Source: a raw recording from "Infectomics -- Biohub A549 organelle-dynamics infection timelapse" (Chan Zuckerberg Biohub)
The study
Live A549 human lung adenocarcinoma cells carrying fluorescent reporters were imaged in 3D over time on Mantis, a combined label-free and light-sheet microscope. The archive describes uninfected, Zika-infected and Dengue-infected conditions; the movies listed with this marker are uninfected (well C3) and Dengue virus at MOI 5 (well B4), nine fields each.

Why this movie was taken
It is one field of the uninfected control, with no virus or vehicle added, for comparison with infected wells. Nobody chose it for what it shows, and it may be uneventful. Top panel: fluorescence, green = H2B (nucleus), magenta = CAAX (plasma membrane). Bottom panel: label-free phase of the same field, one plane. No channel reports infection. 0.201 µm per pixel; 44 frames, 27.9 min apart, from 4.5 to 24.5 h after the other wells were infected (taking the archive's 'hours post perturbation' as the first frame). The fluorescence is a projection that may not span the whole cell depth, reduced in size, with gamma 0.7 and fixed contrast; the brightest parts can saturate. Bleaching, drift and focus were not corrected. Fields of one well can overlap, so they are not independent replicates.

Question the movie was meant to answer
How do the nuclei, plasma membranes, shape, position and number of uninfected A549 cells behave over about 20 h, as a baseline for infected wells?

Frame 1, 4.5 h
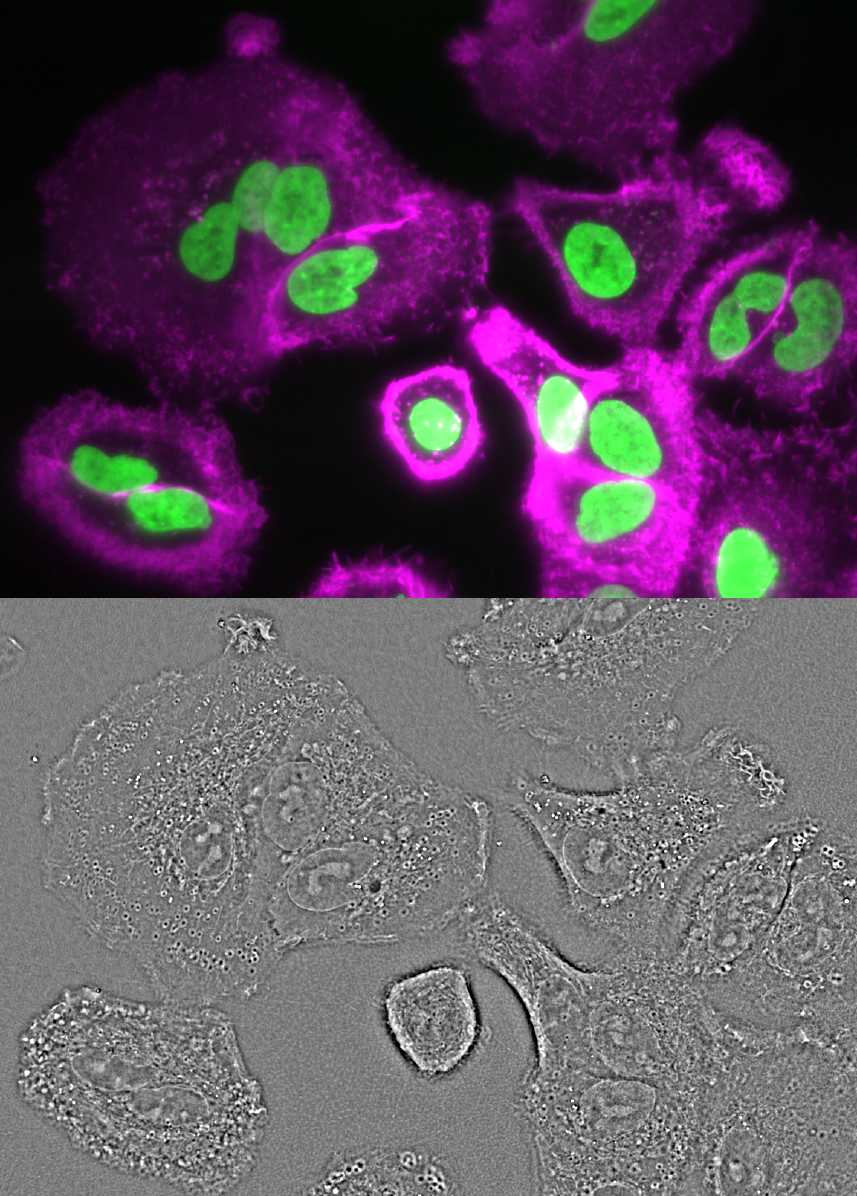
These are A549 cells, a lung adenocarcinoma line that keeps some alveolar type II character, spreading on a substrate as loose epithelial islands with open ground between them. H2B labels chromatin, so it reports nuclear shape, mitosis and chromatin collapse in death. The CAAX tag is a lipid anchor that holds its reporter in the plasma membrane and some internal vesicles, outlining edges, folds and contacts. Normally these cells crawl with actin-driven lamellipodia, remake contacts, and round up to divide about once a day. With no virus added, this field shows how much of that happens anyway, the baseline for judging infected wells.

The population is in interphase: every clear nucleus has smooth, decondensed H2B, with darker gaps that match nucleoli in phase, and no cell shows mitotic chromosomes. Most cells are well spread, with fringed margins, and neighbours share bright membrane seams where they abut or overlap. Several nuclei are notched or bilobed, and the largest cell may hold more than one, plausible in this aneuploid line. The cytoplasm is full of granules, probably lipid droplets, lamellar bodies or endosomes. One isolated compact cell is poorly spread, with intense CAAX around an intact round nucleus; it could be freshly divided, loosely attached or stressed, and later frames should tell.

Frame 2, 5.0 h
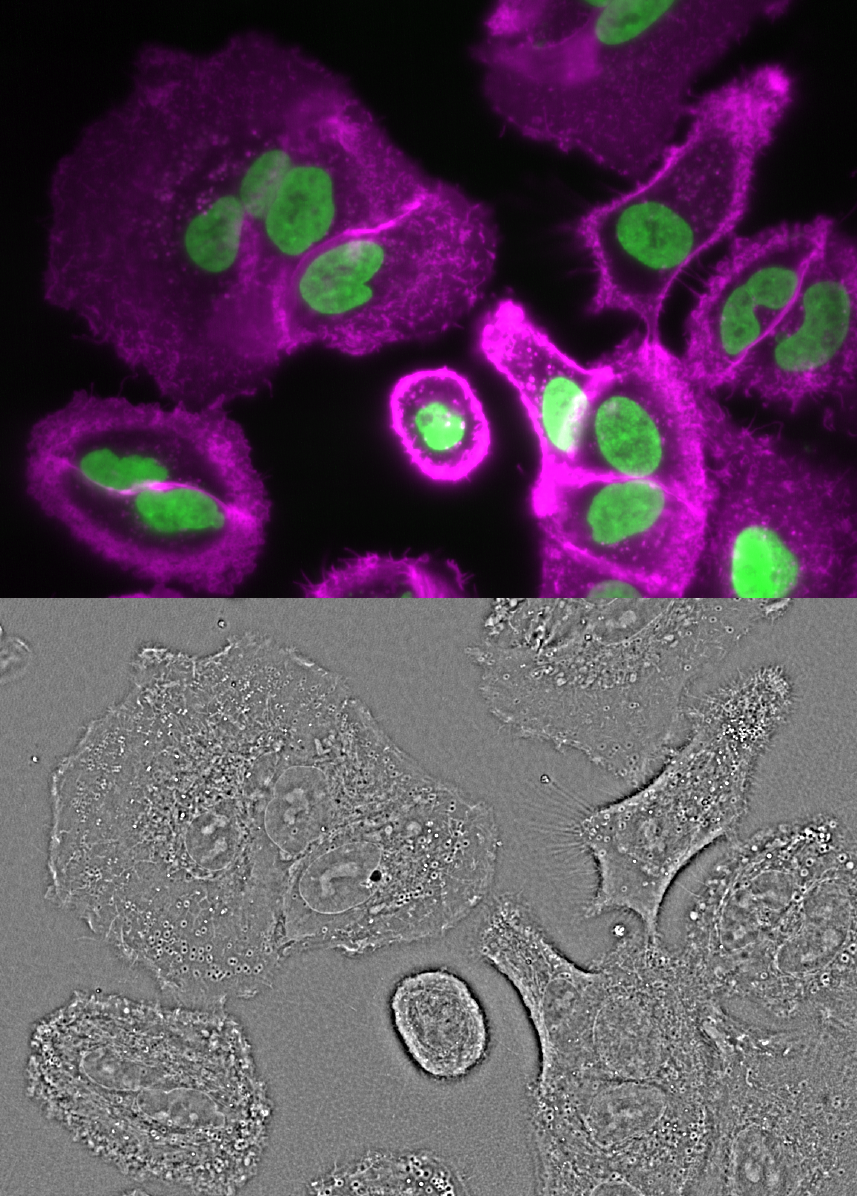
The cell between the upper neighbour and the central island has polarised and crawled. At 4.5 h it was broad and triangular, with a ruffling patch far out on one side; now its nucleus has moved about 10 µm toward that side with the body, and it ends in a narrow, CAAX-dense tip. Its opposite edge has withdrawn, leaving fine retraction fibres on the substrate in phase, and a thin tail still joins it to the island. This fits actin-driven protrusion followed by actomyosin pulling in the rear, with old adhesions releasing more slowly than the body moves. It shows how far an uninfected cell can reshape within one frame interval.

The upper cell of the central island is probably in prophase. The nucleoli that phase showed at 4.5 h have gone and its H2B has become mottled, as expected when chromatin starts to condense, while its nucleus keeps an oval outline and the cell stays spread; the nucleus just below keeps clear nucleoli. The big spread cell has lost the ruffled protrusion at its margin, so some protrusions here are short-lived. The compact cell has neither spread nor divided; it is rounder and its nucleus is now indented, which keeps stress possible, but its chromatin has not collapsed. Most nuclei look dimmer together, more likely bleaching than H2B loss.

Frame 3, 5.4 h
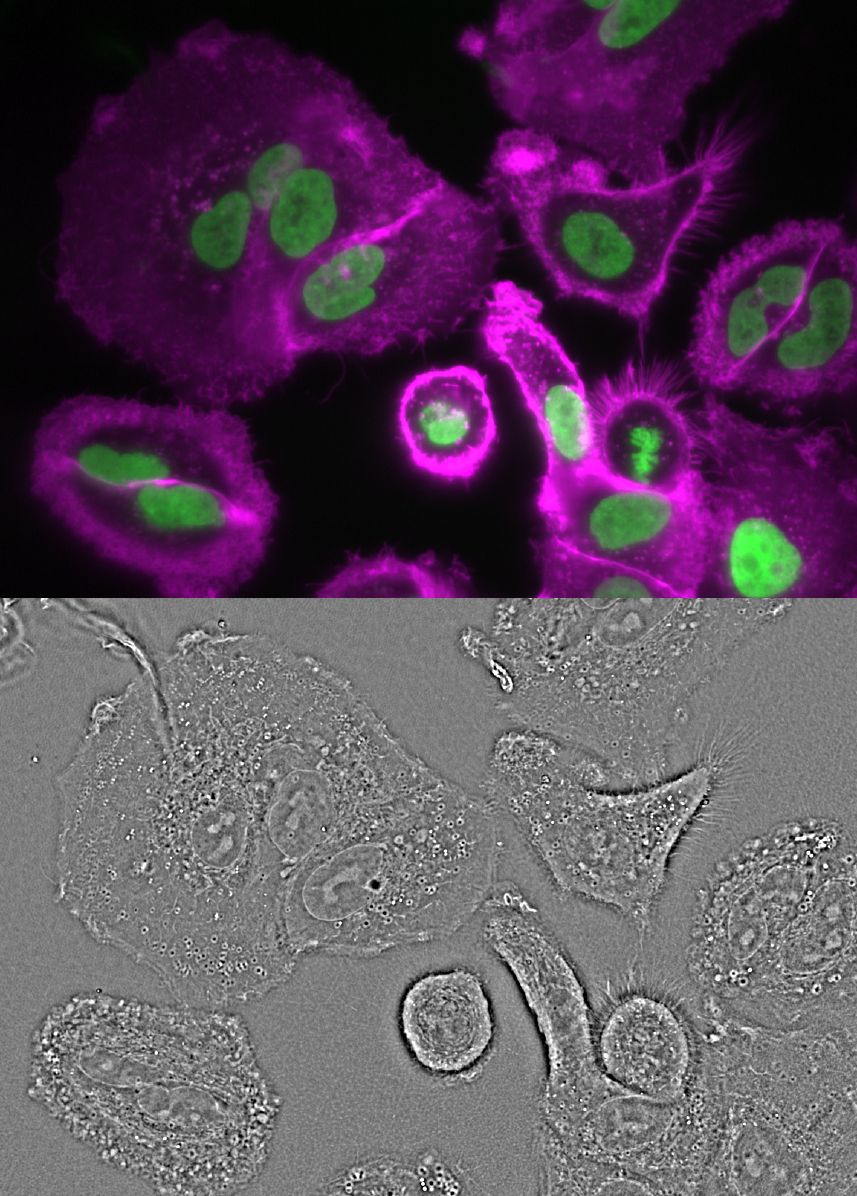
The upper cell of the central island has moved from prophase into full mitosis. Its H2B, still an oval, mottled nucleus at 5.0 h, is now condensed into a ragged, nearly aligned plate seen edge-on, so the nuclear envelope has probably broken down and spindle microtubules are gathering the chromosomes in late prometaphase or early metaphase. The spread body has rounded up, probably through adhesion loss, cortical tension and osmotic pressure. CAAX-marked retraction fibres still tether it to its old footprint, and it stays against the neighbour below.

The crawling cell has reversed: the narrow tip I read as its front has retracted, leaving a fan of fibres, while a CAAX-dense ruffle advances on the opposite side. Its tail to the island is now a thread, perhaps stretched by both cells' retraction. The compact cell remains rounded, its lobed nucleus not in mitosis.

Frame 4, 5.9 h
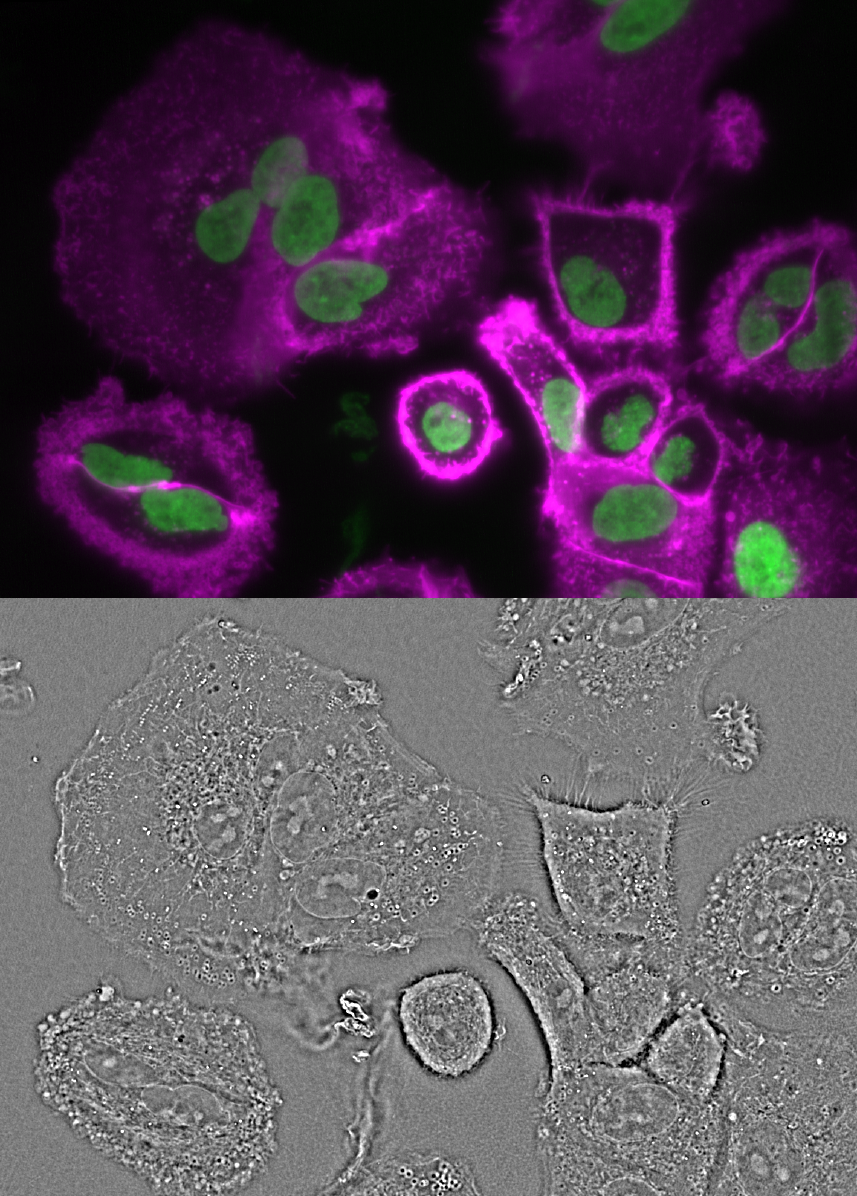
The mitotic cell has divided: within one 28-minute interval its chromosomes separated and a CAAX-lined boundary formed between two daughters. They lie on either side of the former plate, as expected when a spindle pulls sister chromatids apart at right angles to it and the furrow cuts between them. Anaphase itself fell between frames. Their H2B now forms small, lobed, grainy nuclei, consistent with telophase to early G1, with envelopes probably reforming as chromatin decondenses. One daughter has already flattened between the elongated cell and the lower neighbour; the other is still compact and refractile. A midbody cannot be made out, so final abscission is unproven.

The crawling cell has withdrawn both its ruffle and its old tip, becoming four-sided as its nucleus and body shift toward the daughters. Fibres remain on its trailing edge, so the ruffle I called advancing did not set its direction. The compact cell stays round, but its nucleus has smoothed out, so the indentation was reversible and argues against early chromatin collapse.

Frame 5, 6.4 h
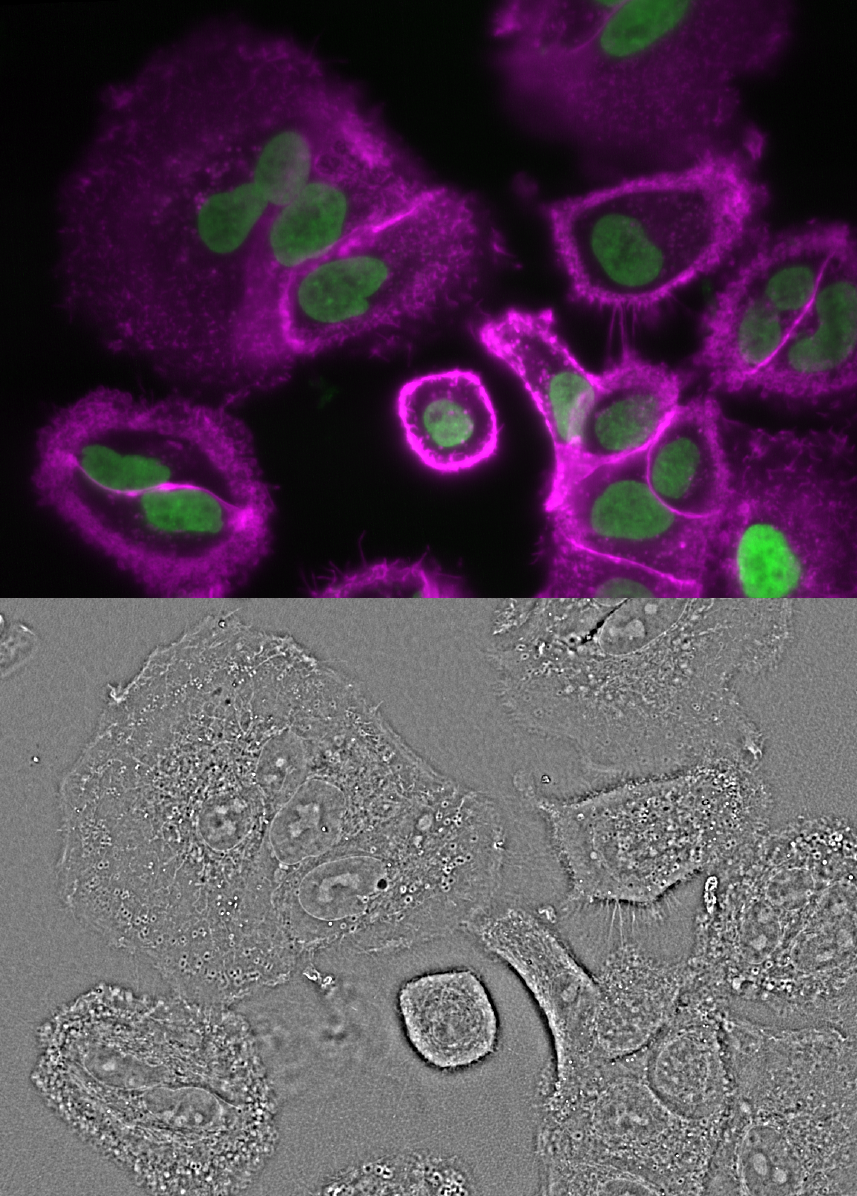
The two daughters have re-entered interphase and are spreading. Their small, grainy H2B masses have swollen into larger, smooth, dimmer ovals, consistent with chromatin decondensing and nuclei growing by import inside re-formed envelopes in early G1. The second daughter has lost its refractile edge in phase, so it too has flattened, probably as cortical tension falls and integrin adhesions and lamellipodia rebuild. Fringed CAAX margins now extend into open ground, while smooth seams join the daughters to their neighbours. The island has absorbed the division without losing cohesion, from metaphase to spread daughters in about an hour. Abscission still cannot be judged.

The crawling cell has reversed again: its nucleus and body have moved away from the daughters, a broad ruffled margin extends on the far side, and new retraction fibres reach back toward the upper daughter. Such repeated switching suggests weakly persistent polarity. The upper neighbour's ruffled protrusion has largely withdrawn. The compact cell has become squarer but not spread, and its nucleus remains intact.

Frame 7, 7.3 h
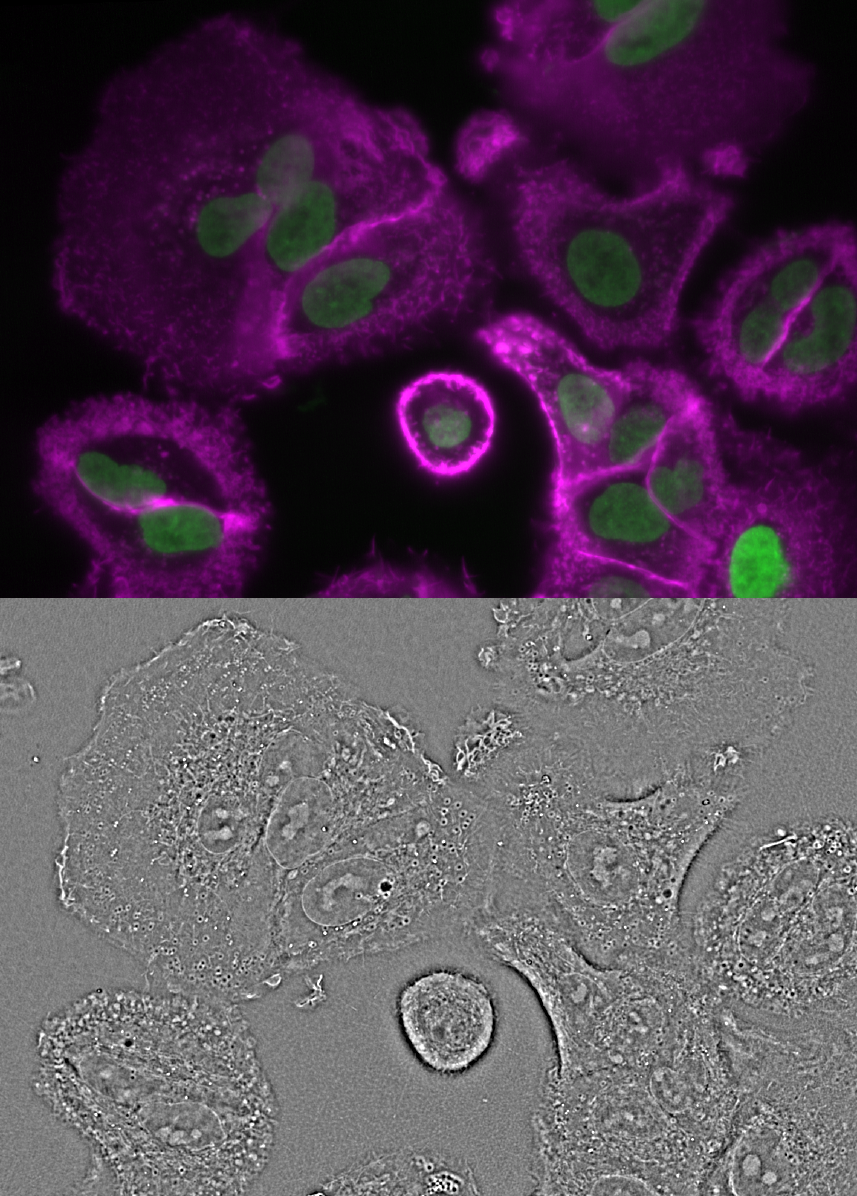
The crawling cell has reversed once more and is now spreading into the gap between the islands. It first sent a pointed protrusion toward the large cells while its lower margin swept back over its retraction fibres toward the daughters; then the protrusion broadened. Its upper and outer edges have become smooth and concave, as expected when contractile actin arcs pull membrane inward between the adhesions that hold the corners. Its margin has lost its dense CAAX rim and its nucleus looks broader and rounder, consistent with a thinner, flatter cell. It now lies close to neighbours on several sides, but no bright CAAX seam shows a mature junction. Ruffled, CAAX-rich patches have appeared between it and the upper neighbour; which cell owns them is unclear.

In the island, the elongated cell has widened, its nucleus rounding as its lower tail shortens. The daughters stay flat and in interphase, though one nucleus looks lobed and patchy. The compact cell is still rounded; since the daughters spread within an hour, recent division is now an unlikely explanation for it.

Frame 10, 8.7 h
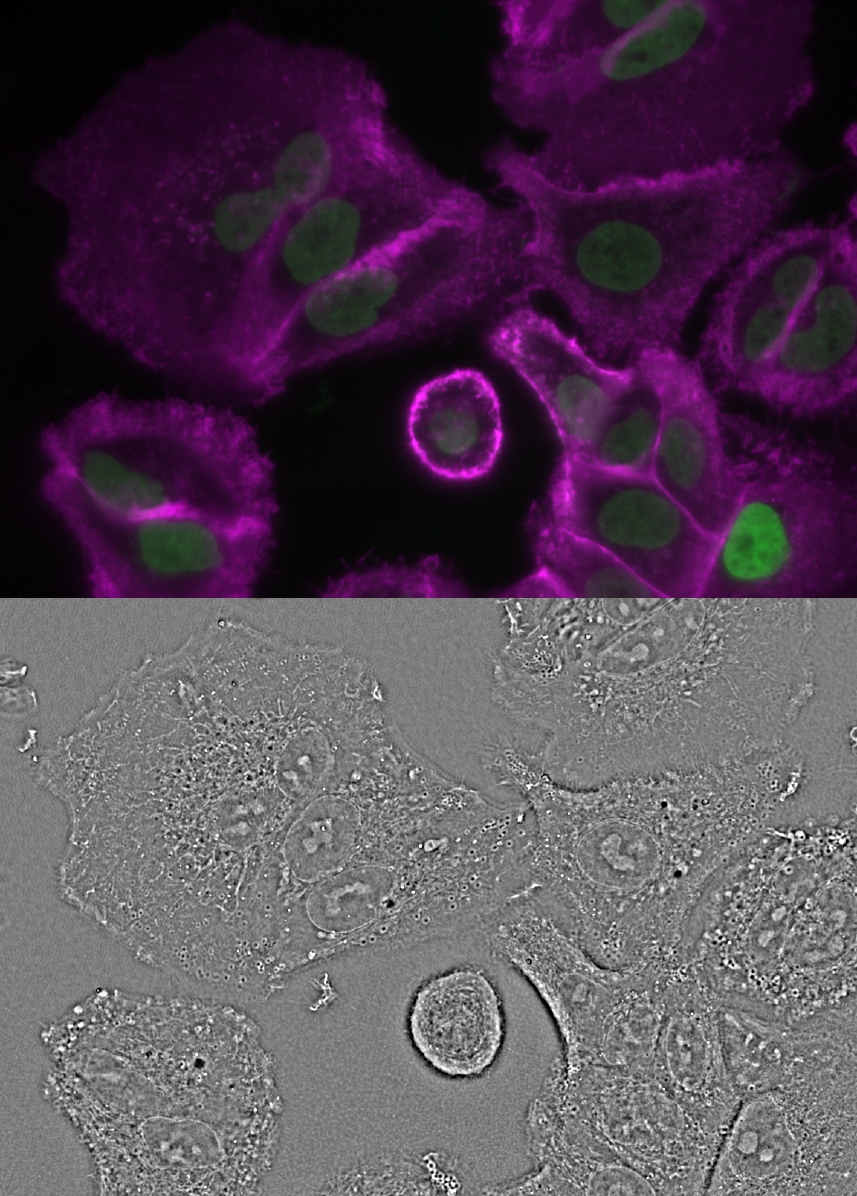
The crawling cell has stopped reversing and wedged itself among its neighbours. It pushed its upper corner toward the large cells by 7.8 h, then fanned a broad, thin lamella toward the outer side, and its upper margin now meets the upper neighbour along a continuous CAAX-rich border. Fine CAAX strands also reach across to the large cells. Contact on several sides probably limits protrusion and holds its polarity, although overlapping membrane would look much the same as a new junction. The ruffled patches were probably the ends of this cell's own thin lamellae, since its corners reached them before they disappeared.

In the central island, the lobed, patchy daughter nucleus is smooth and oval again, arguing against lasting damage, and the seam between the daughters has sharpened. The elongated cell has lost its bright perinuclear CAAX spots, perhaps as endosomes moved or fused. The compact cell remains poorly spread, its membrane crinkled but its nucleus intact. No cell enters mitosis or dies.

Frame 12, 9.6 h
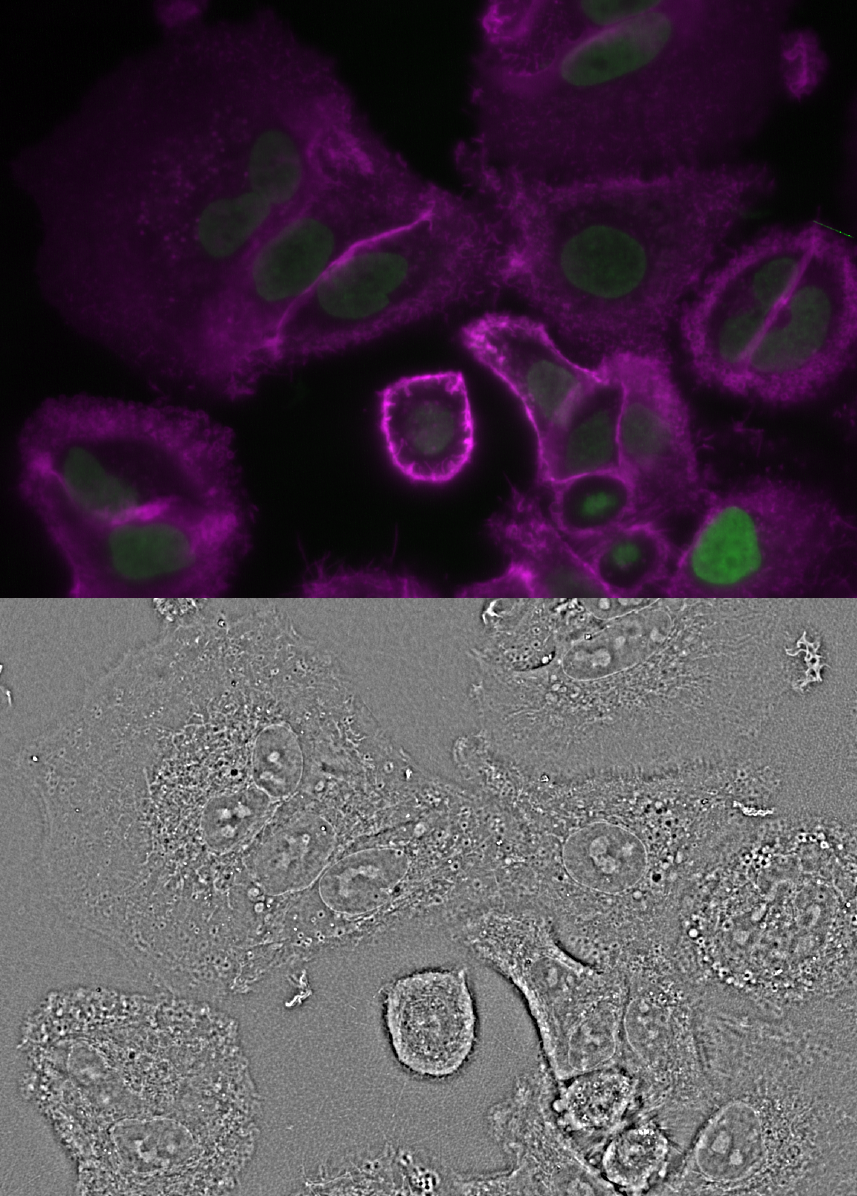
The cell beneath the first pair of daughters has now divided, the island's second mitosis. Its smooth interphase nucleus had become a ragged cluster of condensed chromosomes by 9.2 h, not yet a single plate, so this was probably prometaphase, with microtubules still capturing and congressing chromosomes. Its CAAX rim was already smooth and rounded, consistent with rising cortical tension. Within the next 28 minutes it aligned and separated its chromosomes and furrowed: two small, refractile daughters now each hold one compact H2B mass, consistent with telophase. Separate CAAX outlines enclose them, but abscission remains unproven. They have drawn away from the neighbour with the brightest nucleus, opening a gap, while one keeps contact with the earlier daughters, which stay spread.

The compact cell has gone from round to cornered, with one pointed tip. Perhaps an adhesion there bears tension, but the cell still has not spread. The crawling cell holds its place, and its contact with the large cells looks broader.

